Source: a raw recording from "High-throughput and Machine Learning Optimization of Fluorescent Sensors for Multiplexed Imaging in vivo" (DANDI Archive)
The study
A project to optimize fluorescent sensors. Neurons in primary visual cortex of living mice expressed one green (eGCaMP2+ or jGCaMP7s) or red (jRGECO1a or jRCaMP1b) calcium indicator and were filmed by two-photon microscopy, in several fields and depths per mouse.

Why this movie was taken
It is one recording of many, not chosen for its content, and may be uneventful. Mouse C3 (P90, sex unknown; file name says "Control"), imaging site 1, field 1, expresses jRCaMP1b (red, brighter as calcium rises with firing), excited at 1100 nm. Drifting gratings were shown; their times and directions are not in the file. Left: fluorescence, fixed contrast. Right: dF/F in the same field against each pixel's 25th percentile in this clip, black -3.1% to white +12.4%, with extra smoothing and a 3-frame running mean; fine flickering grain is noise. The clip is an excerpt (raw frames 5375-7174 of 9640, 30 Hz), 12 averaged per frame, so 0.4 s per frame, 0 to 59.6 s. Averaging hides fast changes. No motion or bleaching correction is stated. Scale not recorded; depth not stated in the caption; the picture may be rotated or mirrored.

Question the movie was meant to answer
How well does this red sensor report neuronal activity in visual cortex in vivo during grating stimulation, and does fluorescence change, where and when?

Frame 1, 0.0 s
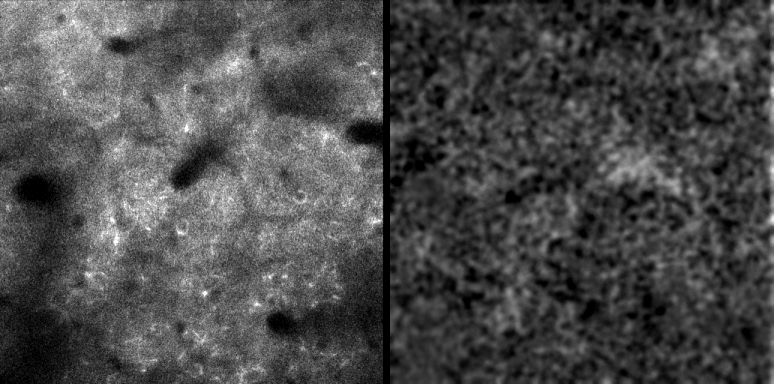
The field is a patch of living mouse visual cortex, where excitatory and inhibitory neurons exchange signals through a dense felt of dendrites and axons, the neuropil, fed by blood vessels. Expressing neurons carry jRCaMP1b: spikes and strong synaptic input admit calcium, which binds the sensor and brightens it. In other work, this sensor's signals outlast the spikes, fading over a second or so, and many V1 neurons prefer particular grating directions. The experiment asks whether drifting gratings drive calcium rises this sensor can report above noise.

Here jRCaMP1b fills mostly diffuse neuropil, with bright puncta and a few small rings; the rings may be cell bodies with sensor-poor nuclei or processes cut across, and without a scale I cannot decide. The dark, sharp-edged ovals and the oblique bar are probably vessels, whose blood lacks sensor, while the broader dim areas may lie under vessels that block light.

Most tissue sits near its baseline, but a diffuse patch beside the oblique vessel is modestly raised in dF/F, with a fainter one farther off. Their soft edges suit shared neuropil activity better than one neuron firing, though slight tissue movement or a vessel change could also contribute. Whether a grating is on is unknown.

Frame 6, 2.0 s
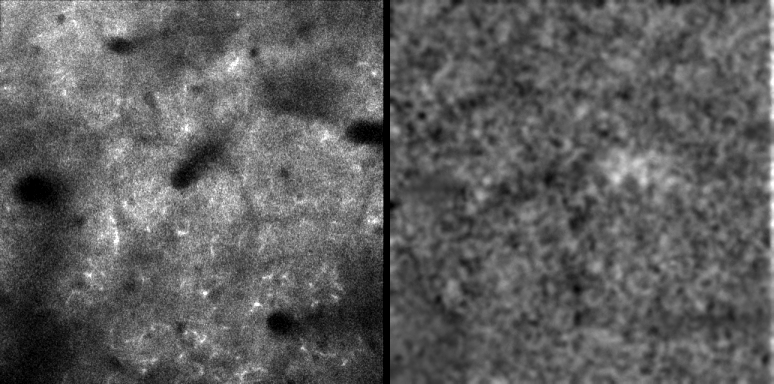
The neuropil brightens broadly over these two seconds: field-average dF/F climbs from about 0.3% to 2.4%, most of it gradually. Loosely shared synaptic and spiking activity in many fine processes, raising jRCaMP1b calcium together, could do this, perhaps from a grating or a change in arousal.

A shift of the tissue in depth is an unlikely cause. The small rings keep their contrast, within noise, and the vessels and puncta hold their places, so the neuropil is brightening where it lies instead of being swapped for differently labelled tissue.

The patch beside the oblique vessel stays about 4.5–5% above the rest of the field throughout, neither spreading nor following the wider rise. That outlasts the sensor's expected fade after one brief burst, so it fits sustained local activity, or a slow optical effect of a vessel, such as changing shade. The fainter distant patch blends into the rising surroundings. No cell body shows a distinct transient.

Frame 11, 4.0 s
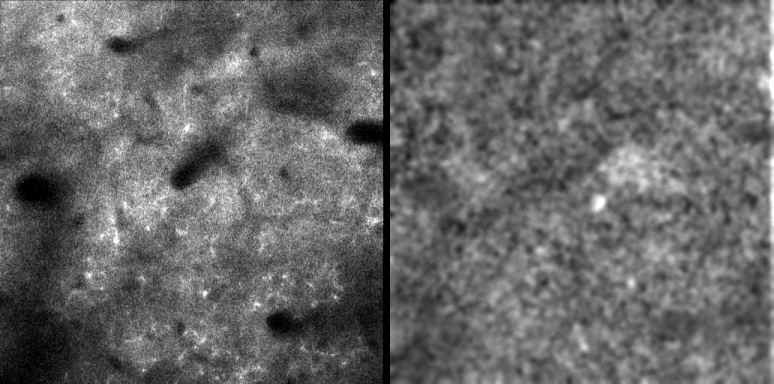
A small, compact structure beside the oblique vessel, next to the raised patch, probably takes in calcium now. It begins to rise near 2.4 s, is plain at 3.2 s and stands about 7% above its surroundings by 4.0 s, while most tissue around it does not follow. That confinement suits spikes in one small cell body, or activity in a dendrite or cluster of boutons cut across. No clear soma outline matches it in fluorescence, so I cannot choose. The averaging of dF/F over three frames could stretch one brief event across these times, so the duration is open.

The broad neuropil rise crests at 3.2 s, near 4% in dF/F, and has begun to ease by 4.0 s, as expected if shared synaptic drive waned. The diffuse patch beside the vessel crests with it, still about 4–6% above the field. Vessel cores look unchanged in dF/F, but dim pixels are damped there, so this says little about stray light.

Two fainter spots brighten as well, one above the vessel and one far below it among bright puncta. The tissue is steady enough that sliding puncta are an unlikely source, so these may be further small active processes. Whether a grating drives any of this remains unknown.

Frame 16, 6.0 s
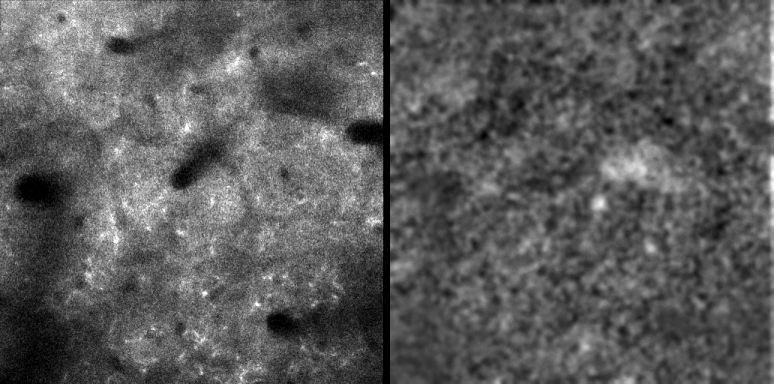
The compact structure beside the oblique vessel holds its calcium up throughout this interval, staying about 7% above its surroundings until 6.0 s. Bright since 3.2 s, it has now lasted nearly 3 s, longer than frame averaging alone would stretch one brief event. Repeated spiking or sustained input to a soma or a cut process could keep jRCaMP1b loaded. The surrounding fine structure does not move or lose sharpness, so a labelled object drifting into focus is a poor explanation, although no soma outline appears in fluorescence.

The neuropil patch also persists, about 4–5% above the field, as a band running away from the vessel. Meanwhile the wider tissue hesitates near 3% and then eases to about 2% by 6.0 s. This split argues against a uniform field-wide brightness change and favours local drive, although a slow change in a vessel's shade could do the same to the patch.

A fainter spot farther off emerges by 6.0 s, too recently to call activity.

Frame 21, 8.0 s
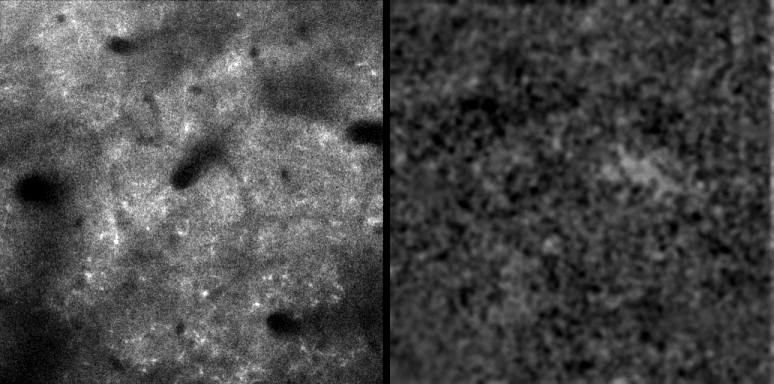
The compact structure beside the oblique vessel loses its calcium signal: from about 7% above its surroundings at 6.0 s it falls to 5% at 6.4 s, 3% at 6.8 s and is nearly gone by 7.2–7.6 s. In V1 cells, jRCaMP1b fluorescence halves about 0.5 s after a grating ends (PMC4846379), so this fade suits the sensor releasing calcium once input or spiking stops, with frame averaging stretching the fall.

The surrounding neuropil sinks from about 2% to baseline over the same period, and the fainter spots dim with it. Waning synaptic drive, perhaps at the end of a grating, or falling arousal could lower them together. The small rings and puncta keep the same contrast and place as before, so the fall does not look like tissue leaving focus.

The neuropil patch follows a different course, staying about 5% above the field as an oblique band through 7.6 s and dimming only by 8.0 s. Its persistence favours a local source, either sustained input or a slow change near the vessel, over field-wide dimming alone. Nothing here ties it to a grating.

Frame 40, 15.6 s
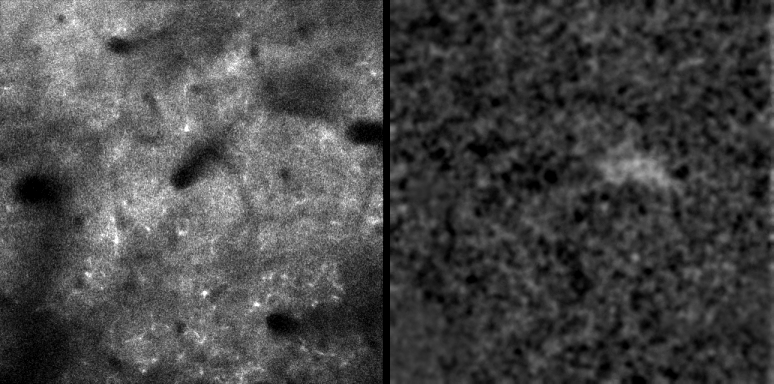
The neuropil runs through a second field-wide wave about 8 s after the first, and the patch beside the oblique vessel now comes and goes. The wider tissue is at baseline until about 9.2 s, rises through 10.0 s, holds a plateau near 3% from 10.8 to 12.8 s and is back near baseline by 14.4 s. A plateau of a few seconds suits sustained shared drive that keeps jRCaMP1b loaded, such as a grating or a bout of arousal. A fainter second patch near the broad shadow rises and falls with it.

The patch stands out at 8.0–9.2 s, hardly does at 10.4 s, is strong at 11.2–13.2 s, is weak at 14.4 s and is back at 15.2–15.6 s over quiet surroundings. It therefore rides on the plateau but also brightens between waves, which suggests a separate local component. Synaptic input or spiking that repeatedly reaches the same processes could load and clear the sensor this way; a changing vessel shade could contribute, but would have to vary within a second or two.

The compact structure that was active in the first wave does not join this one. That selectivity argues against both a general brightness change and a movement repeated with each wave, and fits processes that answer only some inputs.

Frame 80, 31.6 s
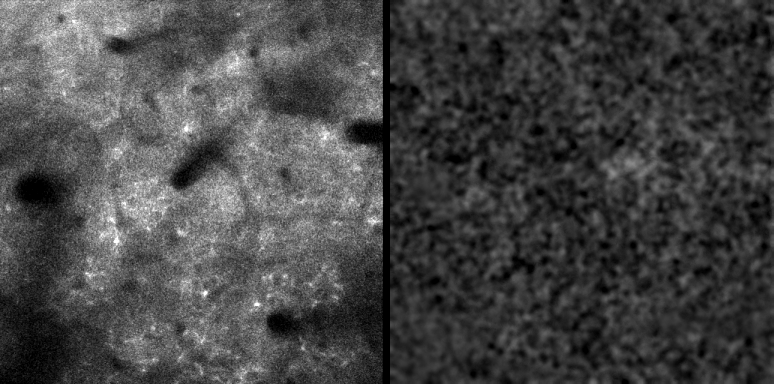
Two compact structures load strongly with calcium during a third field-wide wave. The neuropil rises from 17.6 s, crests near 4% at 19.2 s and is back at baseline by 23.2 s. Both structures, one between the oblique vessel and the broad shadow and one at the upper border of the raised patch, switch on near 18.4 s, stay bright to 21.6–22.0 s and are almost gone by 23.2 s, reaching about 9% and 6% above their surroundings. Lasting about 4 s and fading within a second or so, they suit sustained firing reported by jRCaMP1b. The first coincides with a bright tangle of labelled processes without a dark nucleus, so it is more probably a dendrite or bouton cluster than a sectioned soma. The structure active in the first wave stays quiet.

A fourth wave follows about 8 s later, rising between 25.2 and 26.4 s, cresting near 4.5% at 27.2–27.6 s and gone by 30.8 s. The first structure joins weakly, at 3–4% from 27 to 30 s; the second does not. Repeated gratings of changing direction would produce such evenly spaced waves with different members.

The patch beside the vessel stays raised between both waves and brightens within them, exceeding the field by nearly 7% at 20.0 and 27.2 s. It then breaks into smaller clumps and weakens to about 3% by 31.2 s.

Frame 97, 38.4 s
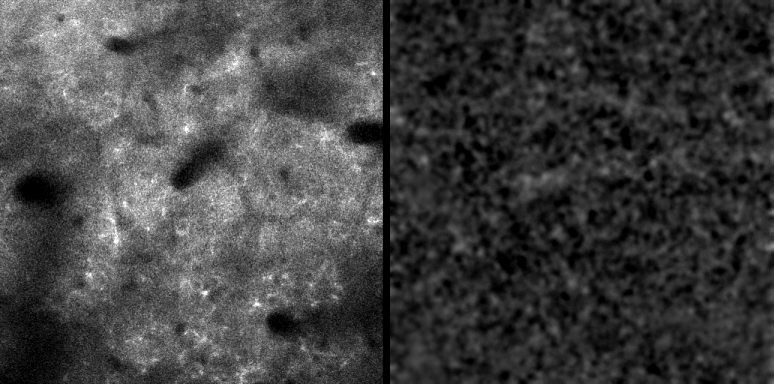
The compact structure just below the oblique vessel, active at 3–6 s, loads with calcium again during a fifth field-wide wave, together with a spot above the vessel that also brightened faintly then. The neuropil passes half its rise at 33.9 s, crests near 4% at 35.2 s and is at baseline by 37.6 s. Both structures stand out from 34.4 to 36.4 s, about 7% above their surroundings, and are gone by 37.6 s; the structures active near 20 s stay quiet.

The return comes 32 s after the first event, four waves later, having skipped the three between. In other V1 work with this sensor, 4 s gratings alternated with 4 s blanks, in eight directions (PMC4846379). If the same schedule in ordered 45° steps was used here, four trials later is the opposite direction, so both structures would prefer one orientation. A depth shift would not pick out the same structures at this interval.

The neuropil patch is still about 3.5% above the field at 32.8–33.6 s, then loses its advantage within about a second and lies slightly below its surroundings during the wave. A faint band on the vessel's other side is raised instead and remains visible to 38.4 s. This could be a switch between local inputs, or a shift in the shade of a vessel above; the oblique vessel itself does not measurably widen.

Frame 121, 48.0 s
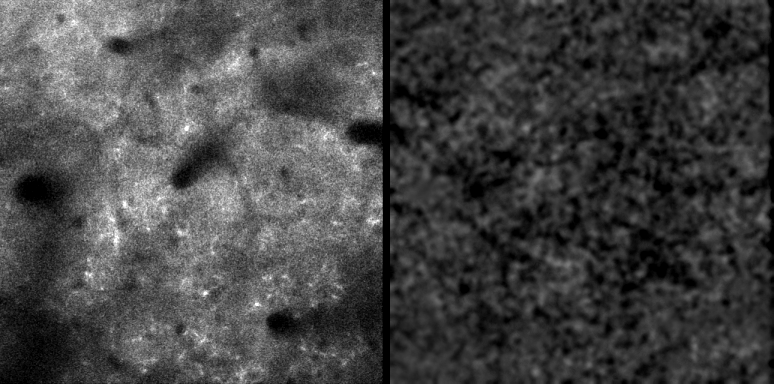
The neuropil goes through a sixth field-wide wave, this time with two humps. dF/F stays near baseline until 41.2 s, rises steeply to about 3% at 42.8 s, drops to about 1% by 44.4 s, rises again to 2% at 45.6 s and is at baseline by 46.8 s. The steep first rise resembles those of earlier waves. The second hump, about 3 s later, could be a late response to the same drive, such as a grating still moving, or a separate change in arousal.

A band of neuropil on the far side of the oblique vessel from the old patch is already raised at 40.0 s, about 2.5% above a quiet field, and stays 1–2% above it through 46 s. The old patch remains about 2% below the field. The local imbalance across the vessel has therefore reversed, through changed local input or changed shading by a vessel.

None of the compact structures active in earlier waves stands out clearly here. A different compact spot beside the vessel brightens at 46.4 s, after the second hump has begun to fall, holds to 47.2 s at about 5% above its surroundings and is fading at 48.0 s. It is probably a brief calcium rise in a soma or cut process, since the tissue shows no matching movement. No grating can be assigned from its timing.

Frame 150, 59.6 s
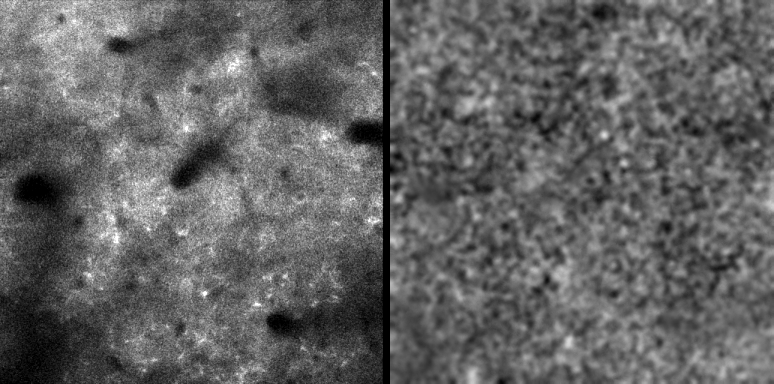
The two compact structures between the oblique vessel and the broad shadow that were active near 20 s load with calcium again, during a seventh field-wide wave. Both appear by 50.4 s, stand about 7–8% above their surroundings from 51.2 to 53.6 s, halve soon after 54.4 s and are nearly gone by 56.0 s. At about 4 s, this matches the length of their earlier event, 32 s before. The pair just below and above the vessel, active near 4 and 35 s, stays quiet.

Two separate groups have now each returned after four waves. If gratings step through eight directions every 8 s, each group is answering opposite directions of the same orientation, as orientation-tuned V1 cells and their processes do in other work. Without stimulus times the axis cannot be named, but movement or arousal alone would not sort the groups this way.

The neuropil crests near 4% at 51.2 s, passes half its fall at 53.9 s and dips about 1% below baseline at 56.4 s. A small rounded area above the vessel darkens further at 55–58 s, for reasons I cannot tell. The next rise begins near 58 s, with the band on the vessel's far side raised and the upper compact structure again weakly active, as it was one wave after its earlier event. jRCaMP1b therefore reports both shared neuropil drive and selective local responses here.

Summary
In this patch of mouse visual cortex, synaptic input and spikes admit calcium into neurons and their fine processes, brightening jRCaMP1b; the signal fades as calcium is cleared and leaves the sensor. Most visible change is in diffuse neuropil, which rises by about 3–4.5% in seven waves cresting near 3, 12, 19, 27, 35, 43 and 52 s, with an eighth starting near 58 s. The spacing averages 8.1 s, and most waves last about 4 s.

Compact structures, probably cut processes or small somata, answer only some waves. A pair just below and above the oblique vessel brightens at about 3–6 s and again at 34–37 s. Another pair, toward the broad shadow, brightens at 18–22 s and again at 50–54 s. Each pair returns 32 s later, four waves on. A neuropil patch beside the vessel is raised through the first four waves and between most of them, most at about 27 s, and is lost between 33.6 and 35.2 s, while a band on the vessel's other side gains. Lateral movement stays below a fifth of a pixel, and fine structure is equally sharp at crests and troughs, so depth shifts do not explain the waves.

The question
Yes for detection, partly for fidelity. jRCaMP1b reports field-wide neuropil responses of a few percent, and compact structures rise about 7–9% above their surroundings. The timing matches a published protocol for this sensor in V1: 4 s gratings after 4 s blanks, eight directions in 45° steps, 40 trials or 320 s (PMC4846379); this full recording lasts about 321 s. Two other fields of this mouse also show an 8 s rhythm. Visual drive is therefore the likely cause, though the stimulus times are absent and remain an inference. Gratings strongly modulate V1 neuropil in other work (PMC5519560).

Dark vessel cores in dF/F do not exclude screen light, because dim pixels are damped there and their raw fluorescence also rises a little. Bright tissue rises about three times more than dark tissue, so light added evenly cannot cause most of each wave; up to about a third could be stray or out-of-focus light. It cannot explain the selective structures. Without convincing soma outlines or spike records, single-cell fidelity and sensitivity stay open.

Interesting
First, local responses recur after 32 s and not after 8, 16 or 24 s. If directions advance in ordered 45° steps, these are opposite directions of one orientation, so the structures are probably orientation tuned. My confidence is moderate, because each pair was seen twice; another field of this mouse shows the same four-trial recurrence. Align all 40 trials to the stimulus file and compute tuning for each structure.

Second, the patch beside the vessel is lost within about two seconds near 34 s, although the waves continue and the vessel keeps its width. The smooth, opposite change across the vessel could be a switch in local input, a response to only some directions, or moving shade from a vessel above. I am confident in the loss, not its cause. Repeated shuffled directions, a depth stack and a calcium-insensitive red protein would separate these.

Third, the structure nearest the broad shadow also responds weakly one wave after each strong response, near 28 and 59 s. That could be a neighbouring direction on a broad tuning curve; confidence is low, and averaging over all trials would test it.

